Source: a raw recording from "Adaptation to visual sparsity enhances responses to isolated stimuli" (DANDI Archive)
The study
The authors use two-photon imaging of genetically targeted neurons in the optic lobe of living, head-fixed fruit flies viewing light and dark patterns, and ask how motion-vision circuits adapt to stimulus sparsity, that is, whether contrast changes are rare and isolated or dense.

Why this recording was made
It is one of many, covering several cell types; nobody chose it for what it shows, and it may be uneventful. Mi1 neurons (medulla cells of the ON, or brightening, pathway) express GCaMP6f (brighter = more calcium). Female Drosophila, 2-7 days old; listed genotype +;UASGC6f;R19F01. One optical plane. Top: fluorescence. Bottom: change from each pixel's median in this clip (grey none, white brighter, black dimmer). First minute (0 to 59.69 s) of a 6 min recording; 195 frames, each averaging 4 raw frames, about 0.31 s apart at the stated 13 frames/s (the file also gives a conflicting 3). Stimuli and their times are not recorded; no scale; the picture may be rotated or mirrored. Background subtracted, smoothed, fixed contrast; bleaching not corrected. Speckle is photon noise; paired black and white edges may be tissue motion; faint stripes may be stray stimulus light.

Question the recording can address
Does calcium in Mi1 neurons change during this minute, and if so where, when and in which direction?

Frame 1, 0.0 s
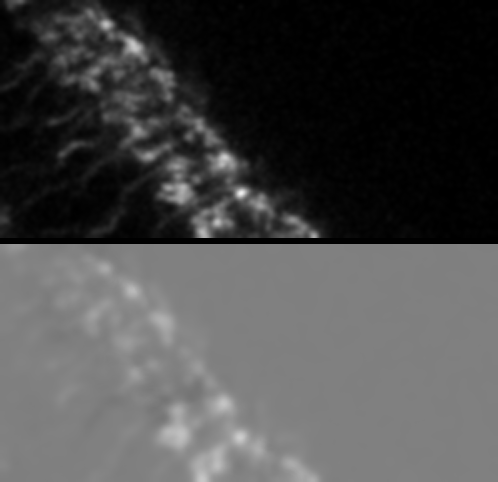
Mi1 neurons repeat column by column across the medulla, about one per point in visual space. Each sends a neurite through the neuropil and arborises in layers M1, M5 and M9-10. From other work, photoreceptor signals reach Mi1 largely through L1, whose glutamate inhibits it; brightening quiets L1, releasing Mi1 to depolarise, take up calcium and excite T4 motion detectors. The study asks how sparse or dense contrast changes adapt such circuits, and GCaMP6f reports the calcium side of that.

Here the arbors of many neighbouring Mi1 cells form a knotted band, with thin neurites leaving one face and crossing nearly unlabelled neuropil. The band is probably one arbor layer, but the frame does not settle which, and no cell bodies are clearly identifiable.

Calcium appears above its typical level for this minute in most arbors, most strongly in the clustered arbors at the lower end and in varicosities along the band's outer border. The connecting neurites barely differ from their median, though they are dim. This unevenness could reflect columns seeing different light, or simply more indicator in some arbors. An elevated start could be a visual response, perhaps to scan onset, or partly uncorrected bleaching; whether and how fast it falls will help separate these.

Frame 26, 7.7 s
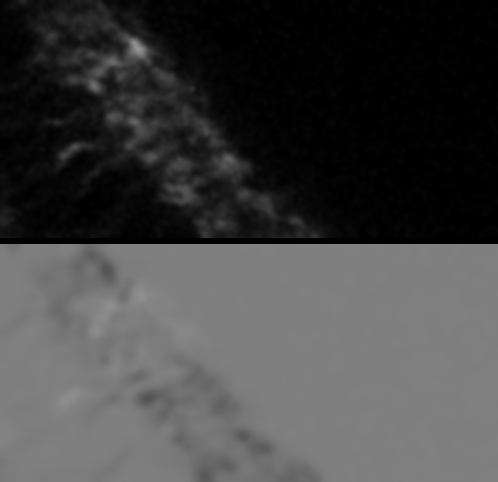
Mi1 calcium rises and falls three times in under eight seconds, which irreversible bleaching cannot do. It first climbs to a peak at 0.3 s, about 60-110% above median along the whole band, perhaps a visual response to scan onset. It then drains over a second or two: by 2.5 s the upper arbors lie below median while the clustered arbors nearer the lower end stay level or slightly raised.

At 4.3 s calcium surges along nearly the whole band, most at the extreme lower end, and about two seconds later, near 6.5 s, it surges again, with the connecting neurites rising too. In both surges the upper patch outlasts the rest. At 5.2 s it is still slightly raised while the lower half has fallen well below median, and in the second surge it peaks near 7.0 s, about half a second after the middle. By 7.7 s most arbors are low once more.

The shared onset fits many retinotopic columns brightening together and being released from L1 inhibition. The different endings suggest that columns lose their drive at different moments, or clear calcium at different rates. A small focus shift could add to the swings, but hardly explains opposite changes at the two ends.

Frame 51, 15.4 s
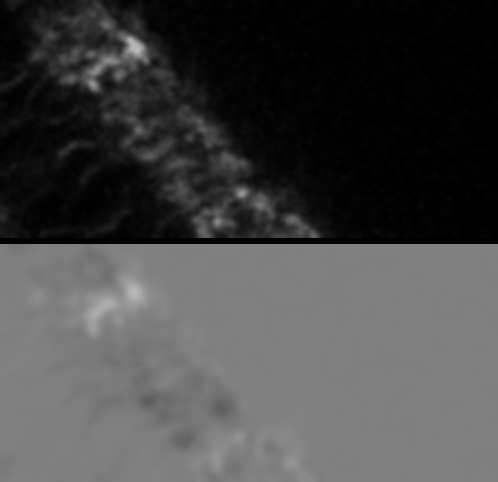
Mi1 calcium surges in a regular rhythm, about once every two seconds. After the surges at 4.3 and 6.5 s, further ones come near 8.6, 10.8, 12.8 and 14.6 s, with lows well below median near 9.8, 11.8 and 13.8 s. The band-wide peak grows from about 40% above median at 4.3 s to about 95% at 12.9 s. Another fly's Mi1 recording in this dataset surges at nearly the same times, so the rhythm probably follows a shared stimulus schedule, not a rhythm of the cells' own.

Each surge begins along nearly the whole band and ends unevenly. At 8.3 s the middle rises with its neighbours; by 8.9 s it has lost most of its gain while the upper patch and lower arbors have climbed further, and the same handover follows at 11.1 s. At 15.4 s the upper patch is still raised while the middle has dropped below median.

All these columns therefore probably receive brightening together and escape L1 inhibition together, but the middle responds briefly and undershoots, whereas the two ends stay active longer. Columns could be viewing different parts of the display, or differ in how quickly inhibition returns. The arbors keep their positions and detail through the surges, so focus shift is a poor explanation.

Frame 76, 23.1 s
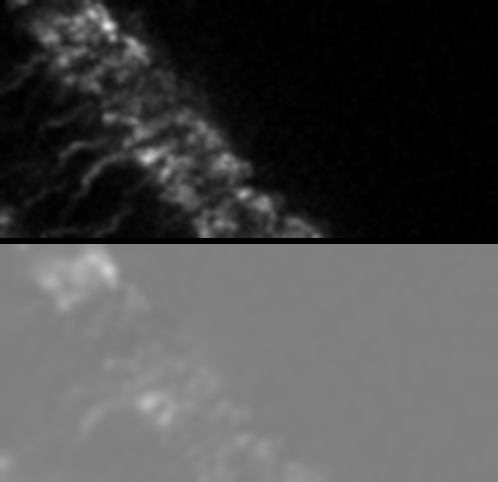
Mi1 activity changes from a rhythm of brief surges to a sustained, uneven elevation. At 16.6 s calcium surges along nearly the whole band, the seventh surge at roughly two-second intervals, and by 17.8-18.2 s almost every arbor is a third to two-thirds below median. No comparable surge follows. Instead the arbors at the extreme upper end rise from 18.8 s and then stay roughly 40-100% above median, joined within about a second by a middle cluster. The lower end remains low until about 20.6 s and is back around or above median by 21.2 s. The favourites have also changed: at 20.6 s the outer part of the upper patch, which led the earlier surges, is below median right beside raised arbors.

The repeated brightening has probably stopped or given way to a steadier scene, leaving some retinotopic columns with continuing release from L1 inhibition. In other work Mi1 calcium decays within about two seconds of a step of light to a lasting plateau (PMC6845231), so prolonged elevation fits maintained or renewed light in those columns.

A curved neurite rises with the middle cluster it appears to join and stays raised with it, as expected if calcium rises through one Mi1 cell.

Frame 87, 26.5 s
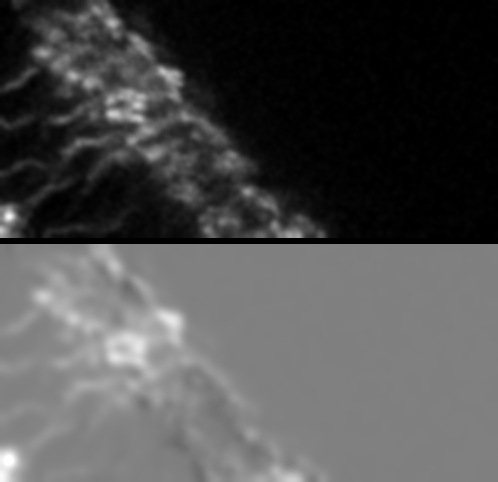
Mi1 calcium first subsides in the columns active at 23.1 s: the upper-end arbors and the middle cluster fade, mostly by 25.8 s, and the curved neurite loses its gain with the middle cluster, which supports reading its earlier rise as calcium. Arbors at the extreme lower end instead climb, to about double their median around 25 s. This fits input moving away from some retinotopic columns and reaching others.

At 26.5 s arbors in the dim gap between the upper patch and middle cluster abruptly stand out, rising to nearly three times their median, with neighbouring varicosities at the outer border, while most of the lower half barely changes. The tissue also shifts sideways at this moment, leaving paired light and dark edges along the band, and slight movement could reveal other parts of the cells. But so small a shift hardly explains so large and bounded a rise, so a local response has probably begun there.

A patch across the neuropil, possibly another Mi1 arbor layer, is already raised at 23 s, climbs further from about 24.6 s and is brightest at 26.5 s. Its rise starts before the sideways shift, so calcium or a slow change of depth must contribute.

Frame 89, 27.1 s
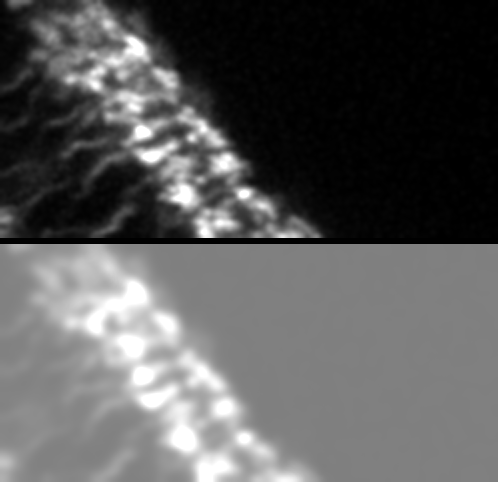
Mi1 calcium surges along the band in sequence, upper columns first. By 26.8 s calcium has climbed steeply in the upper arbors, including those in the former dim gap, while most lower arbors remain near median; only the extreme lower end, already raised before, is high there. By 27.1 s the middle and lower arbors have surged too, as about half of the extreme upper end and some early risers in the gap begin to fade. This order fits a bright edge or region crossing successive retinotopic columns and lifting L1 inhibition in turn, although columns responding with different delays to one shared brightening could look similar.

Most arbors keep recognisable shapes and positions as they brighten, so calcium explains this rise better than a shift. The gap that brightened at 26.5 s keeps the same pattern as it climbs further, so that was the leading part of this surge.

The neurites, though dimmer, rise about as strongly for their size and in the same order: those at the upper levels peak at 26.8 s and the lowest at 27.1 s. Calcium therefore probably rises throughout each cell. The patch across the neuropil fades meanwhile.

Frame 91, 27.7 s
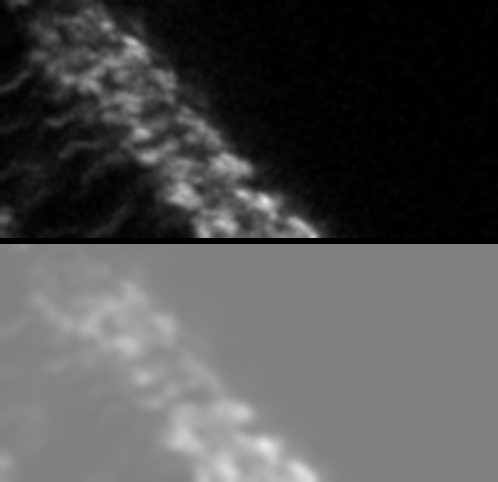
Mi1 calcium now falls in the order it rose, with the upper columns leading and the lower end last. By 27.4 s the upper and middle arbors have already lost much of their gain, while a varicosity on the lower outer border and the arbors at the extreme lower end are still climbing. By 27.7 s these late responders are falling too, yet the lower third stays the most raised and the rest only modestly above median.

A late rise beside an ongoing fall supports input sweeping across retinotopic columns, though column-specific delays remain possible. The loss of most of the gain within about 0.6 s suggests that Mi1 depolarisation was brief, with calcium probably extruded or buffered once the drive ended; returning L1 inhibition could hasten this.

The arbors look softer at 27.7 s and an upper neurite becomes clearer as others fade, so slight movement probably exaggerates the final drop, but the ordered decline began while the arbors were sharp.

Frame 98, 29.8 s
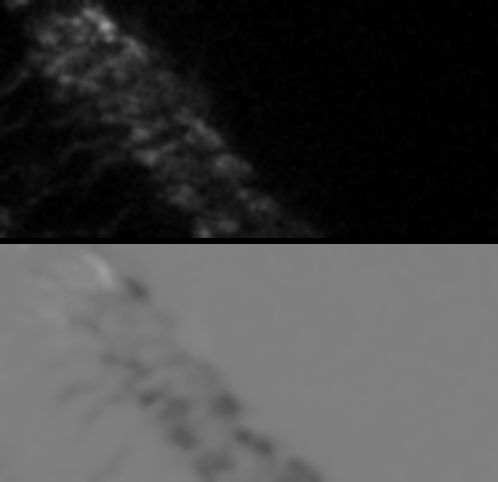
Mi1 calcium drains from most columns, but the lower end, last to peak, now falls fastest and furthest. By 28.3 s its arbors have reached or dropped below median while the upper third stays raised, so my earlier account of a decline in the order of the rise holds only for its start. The extreme upper arbors even gain calcium between 27.7 and 28.3 s, probably because brightening reached those columns again as the lower ones lost drive.

Most of the fall is over by 28.9 s, and the lower columns then stay low for about a second. This looks like rapid calcium clearance down to a resting level, perhaps held there by L1 inhibition if those columns view darkness. Below median need not mean below rest, because frequent surges raise the median.

By 29.8 s only the upper end remains slightly raised. Its bright strip beside a dark patch on the outer border could partly reflect a small tissue shift, but the broad lower decline is hard to explain that way.

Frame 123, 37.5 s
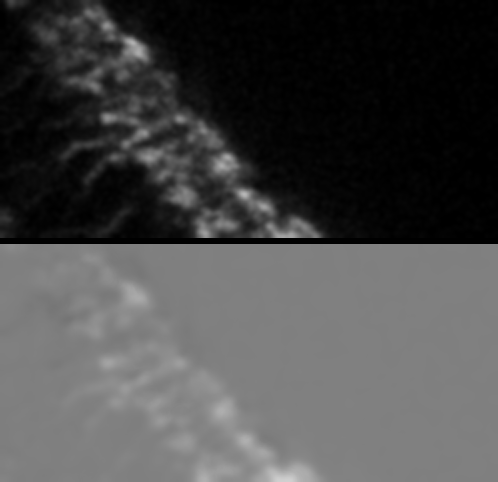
Mi1 calcium recovers from its trough, then rises in small groups of columns before most of the band joins in. By 31.1 s the lower arbors are back near median, so their low state was temporary. A modest rise spans the band just below its middle at 32.3-33.8 s. By 35.1 s it is strongest in one outer-border varicosity and inner arbors beside it, and at 36.3 s the varicosity is fading as the extreme lower end climbs.

This succession could be input drifting across retinotopic columns, far more slowly than the sweep near 27 s, or separate local brightenings; brief surges between the sampled moments could be missed.

At 37.5 s calcium is raised along most of the band, most at the lower end, while the upper inner arbors stay near median. Many columns have probably been released from L1 inhibition together. Arbors and neurites also look crisper, so refocusing may exaggerate this rise. The bright-dark pair at the upper end disappears by 32.3 s without a comparable surge, which favours a small tissue shift there.

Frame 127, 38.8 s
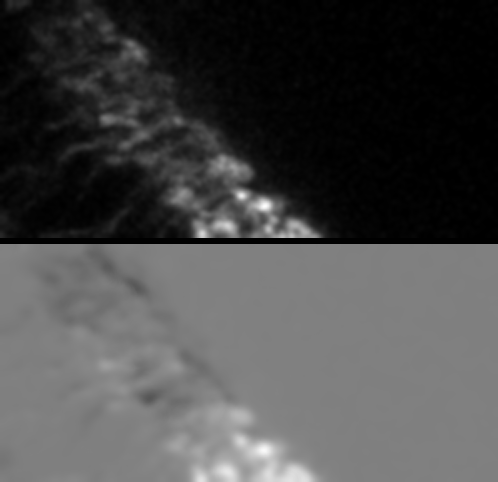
Mi1 calcium stops being shared along the band and becomes concentrated in the lower columns. The broad rise fades over roughly a second, except in the middle cluster, which climbs further at 38.2 s and is still raised at 38.5 s while inner arbors just below it reach or drop below median. Then, between 38.5 and 38.8 s, calcium surges in nearly all arbors of the lower third as the middle cluster fades and many upper arbors lie below median.

This abrupt, spatially bounded onset fits brightening reaching a contiguous group of retinotopic columns and lifting L1 inhibition there, with neighbours probably still viewing darkness. Unlike the surge near 27 s, the lower columns lead; whether the activity spreads upward is not yet visible.

The curved neurite brightens and fades with the middle cluster again, further supporting the idea that they share a cell. A thin dark outer edge from 38.5 s probably reflects slight tissue movement, which cannot readily explain the lower surge.

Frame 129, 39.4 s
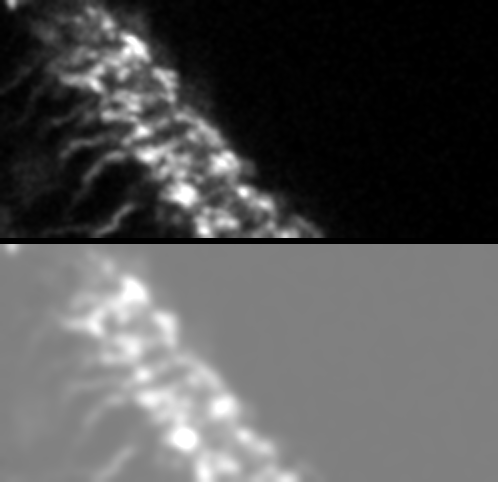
Mi1 calcium now spreads up the band from the lower columns, answering the question left at 38.8 s. At 39.1 s calcium peaks across the lower third, where a rounded inner arbor and an outer varicosity rise steeply while most upper arbors stay near median. By 39.4 s the middle and upper arbors have surged, the extreme upper end only modestly, and the lowest arbors are already fading.

This fits brightening sweeping across retinotopic columns and relieving L1 inhibition in turn, in the opposite direction to the surge near 27 s. The reversal weakens my alternative of fixed column-specific delays, which should give the same order each time, though delays could vary with stimulus.

The neurites follow the sequence: the lowest brightens by 39.1 s, the curved one higher up only by 39.4 s, as expected if depolarisation raises calcium throughout each cell. Crisper arbors and a brighter patch across the neuropil suggest slight refocusing may add to the final rise.

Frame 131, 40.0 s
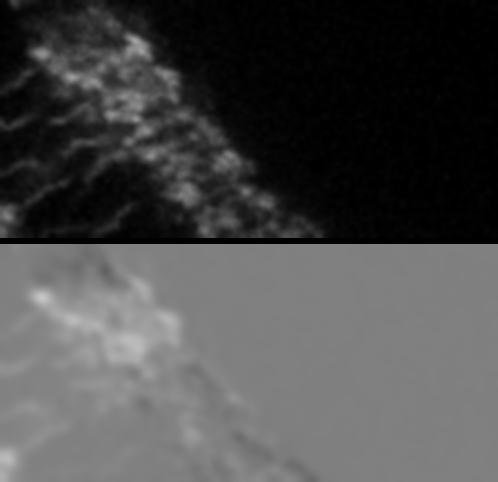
Mi1 calcium drains from the lower columns first, following the order in which they rose. By 39.7 s the lower third, including its rounded inner arbor, has lost most of its gain while many upper arbors remain well raised. By 40.0 s the lower half lies around or slightly below median and only the upper part of the band stays moderately raised. This fits brightening having swept up the retinotopic columns, with drive ending first where it began; calcium clearance, probably aided by returning L1 inhibition, would account for the fall within about half a second.

The neurites extend the sequence. Those joining the upper band peak at 39.4-39.7 s as the lowest one fades, so calcium probably follows the same order through the cells' connecting processes as through their arbors. The patch across the neuropil also rises at 39.7 s, perhaps another layer of the upper columns responding.

Tissue movement complicates the end of this interval: the band has shifted slightly by 40.0 s, so part of the extreme upper end's drop below median may not be calcium. The staggered decline among arbors that keep recognisable shapes is safer evidence.

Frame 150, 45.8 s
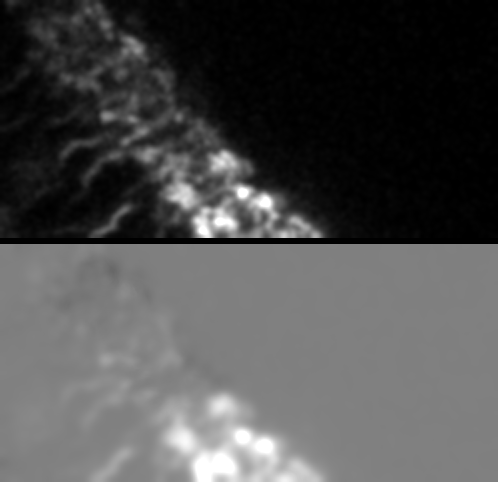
Mi1 calcium settles into a quiet spell lasting several seconds, then surges from the extreme lower end upward. By 40.9 s the upper arbors have lost their gain and most of the band lies below median, where it largely remains at 41.8 s, probably with L1 inhibition restored or little new brightening. Recovery is slow and local: outer arbors around the middle edge slightly above median between 43.1 and 44.9 s, and the lower arbors return to about median, while the upper end stays low.

At 45.2 s the extreme lower end leaps to about two and a half times its median. Calcium climbs through the arbors just above it by 45.5 s, and by 45.8 s the whole lower third is strongly raised while the extreme lower end has begun to fall and most upper arbors stay near median. This repeats the lower-first onset of 38.8 s, fitting brightening that enters the same retinotopic columns and moves up through them.

The lowest neurite brightens sharply at 45.8 s with its neighbouring arbors, supporting calcium entry throughout those cells. Focus is steady, so movement cannot explain so large and bounded a rise.

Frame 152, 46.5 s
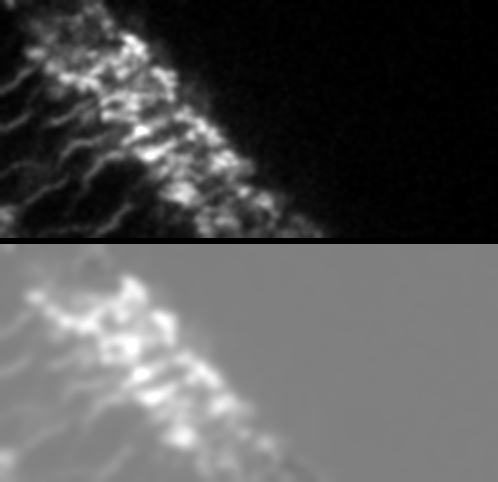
Mi1 calcium again travels up the band, column group by column group, as the surge that began at the extreme lower end continues into a sweep. By 46.2 s calcium is already falling in the lowest arbors while the rounded inner arbor and an outer varicosity just above them climb to their highest level. By 46.5 s these fade in turn as the middle and upper arbors surge, leaving the extreme upper end only slightly raised and the lowest arbors close to median.

The order matches the 38.8-39.4 s surge, as expected if a bright edge again crossed the same retinotopic columns, lifting L1 inhibition in each, but the pace is slower. Then the peak crossed the whole band in about 0.7 s; now, some 0.9 s after the extreme lower end peaked, the extreme upper end has still to surge. Decline at the back while the front still rises shows that each column's response is brief, so calcium clearance begins almost at once.

Neurites brighten in step with their level of the band, the lowest already fading as the curved and upper ones peak, which fits calcium spreading through each active cell.

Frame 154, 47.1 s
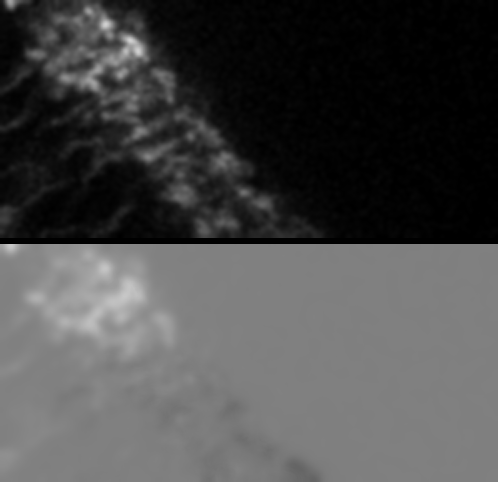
Mi1 calcium completes its sweep by reaching the extreme upper columns, then drains from the band behind the front. At 46.8 s the arbors at the extreme upper end, only slightly raised 0.3 s earlier, rise sharply, and their upper outer neighbours climb further, while the middle and lower arbors lose most of their gain. By 47.1 s the upper third is falling too but remains moderately raised, with most columns below it at or slightly under median.

Brightening has probably now reached the last retinotopic columns in view, while clearance, perhaps aided by returning L1 inhibition, empties those it left. The peak took about 1.2 s to cross the band, from 45.6 s at the extreme lower end to 46.8 s at the upper end, whereas the sweeps near 27 and 39 s took roughly 0.5 and 0.7 s. Each column's response still lasted about 0.7 s at half height, as in those faster sweeps, so the pace of the front changed more than the cells' own time course, as expected if the edge moved more slowly.

A bright spot beyond the upper inner edge could be another active arbor or one shifted into plane.

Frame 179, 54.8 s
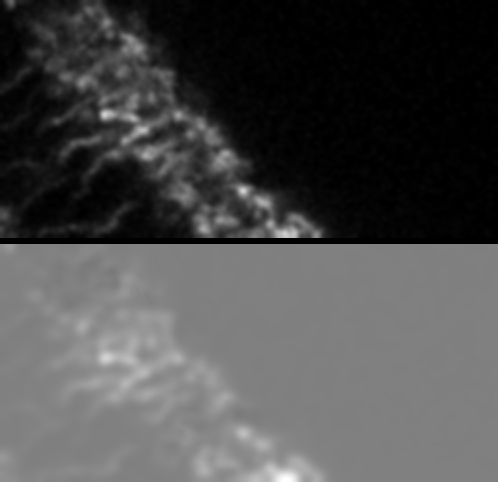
Mi1 calcium drains along the whole band after the sweep, then recovers over several seconds in different columns at different times. By 48.3 s even the upper columns have fallen below median, and the middle and lower arbors lie far lower than at 47.1 s, so they had not yet emptied then, as I implied. Sweeps near 27, 39 and 46 s have each been followed by a broad low. Renewed L1 inhibition in darkness could explain this, as could reduced excitability after strong drive; without stimulus times I cannot separate them.

Lower arbors partly recover by 49.5 s, while the middle stays low until about 51.1 s. The middle cluster and its neurites are then modestly raised at 52.3-53.5 s, and by 54.8 s calcium is higher there and strongest at the extreme lower end. This fits separate brightenings or the start of another lower-first sweep. Arbors look soft at 48.3 s and neurites crisp later, so focus probably exaggerates both fall and recovery.

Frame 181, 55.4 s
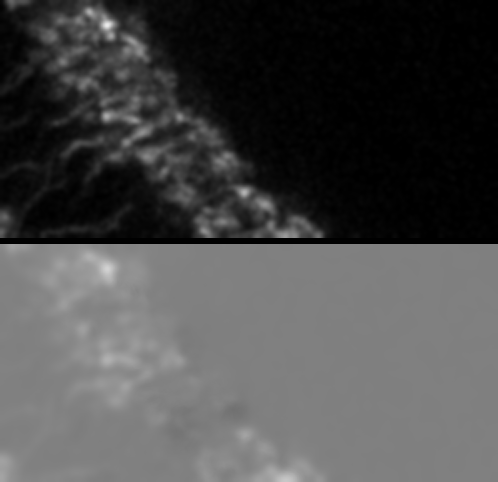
Mi1 calcium shifts from the lower and middle columns to the extreme upper end. At 55.1 s the middle cluster and lower arbors are still raised, though the extreme lower end has begun to fade. By 55.4 s the upper-end arbors rise abruptly, most in one outer varicosity, while arbors between the middle cluster and the lower end sink to or slightly below median and the lower end keeps only part of its gain.

This does not look like the lower-first sweep I suggested at 54.8 s, because no rise passes through the intervening columns. Separate brightenings fit better, with L1 inhibition probably lifting at the upper end while drive wanes below. It could also be the start of an upper-first sweep, as near 27 s, but no downward spread is visible yet.

Movement probably contributes: the upper end shows a paired light and dark edge at 55.1 s, then the patch across the neuropil and other neurites emerge as arbors sharpen. Sharpening alone would not explain the simultaneous fall in the lower middle.

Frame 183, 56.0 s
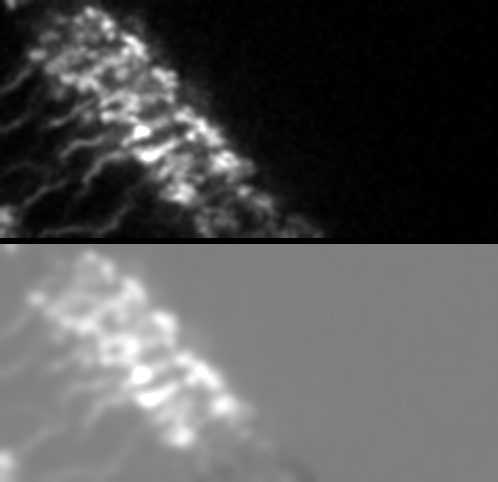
Mi1 calcium sweeps down the band, so the upper-end rise at 55.4 s was the start of an upper-first sweep, not the separate brightening I favoured. By 55.7 s calcium has surged through the upper third, most in outer varicosities, while columns below the middle sit under median. By 56.0 s the peak has moved to the middle cluster, the outer arbors beside it and the rounded inner arbor below. The extreme upper end is already fading and the lowest columns remain near or slightly below median.

This matches the direction seen near 27 s, so the same columns have now been crossed twice each way, as expected if bright edges moving in opposite directions lift L1 inhibition in turn. The lower end loses its earlier gain before the front arrives, through clearance of its previous response or perhaps local darkening.

The upper and curved neurites reach their brightest with the middle columns at 56.0 s, and the lowest neurite begins to rise as the front nears. The tissue neither shifts nor sharpens noticeably, so calcium spreading through each cell explains the neurites better than refocusing.

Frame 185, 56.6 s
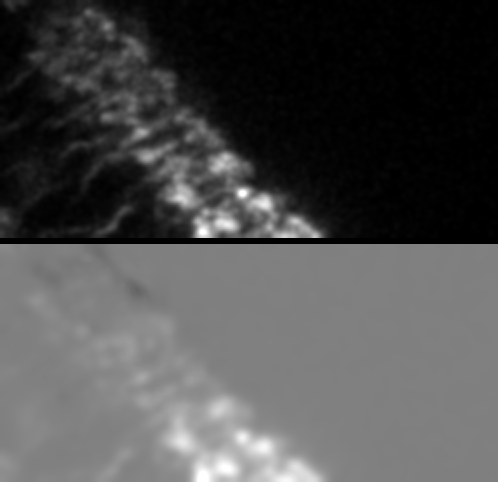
Mi1 calcium completes its downward sweep, handed from the middle columns to the lowest ones. By 56.3 s the upper third has lost most of its gain, while the rounded inner arbor and outer varicosities below the middle peak and the inner arbors of the lower end begin to rise. By 56.6 s these mid-lower sites are fading and the extreme lower end has surged from near median, leaving most upper columns at or only slightly above it. The peak crosses the band in about 1.0 s, from 55.7 to 56.6 s. That is close to the 1.2 s of the upward sweep near 46 s and slower than the 0.5-0.7 s of those near 27 and 39 s, as expected if edges of differing speed lift L1 inhibition in both orders.

The lowest neurite brightens at 56.3 s as those higher up fade. A uniform refocus would not produce that handover, but calcium following the sweep through each cell would. The patch across the neuropil also fades after the middle columns peak; it may be another Mi1 layer responding. A dark upper outer edge suggests slight movement remains.

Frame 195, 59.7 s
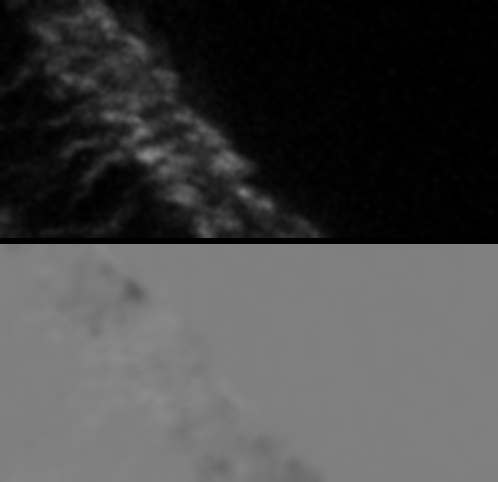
Mi1 calcium drains from the last columns the sweep reached, and the band sinks into another broad low before recovering slowly. By 57.2 s only the extreme lower end remains raised, while middle columns are already below median. By 57.5 s the lower end has lost its gain too, and by 58.2 s its arbors are among the furthest below median. The trough therefore roughly follows the sweep downward, which suggests each column undershoots after its own response, through darkening behind the edge with renewed L1 inhibition or reduced excitability after strong drive.

Recovery is gradual: most arbors are near median by 59.1 s, and at 59.7 s the middle inner arbors are slightly above it while the lower end stays slightly low. Arbors are soft at 57.5 s, so focus may deepen the low there. An upper outer spot stays dark as its neighbours recover, probably from a small tissue shift. The return to about median after the sweep also argues against bleaching as the main cause of the minute's falls.

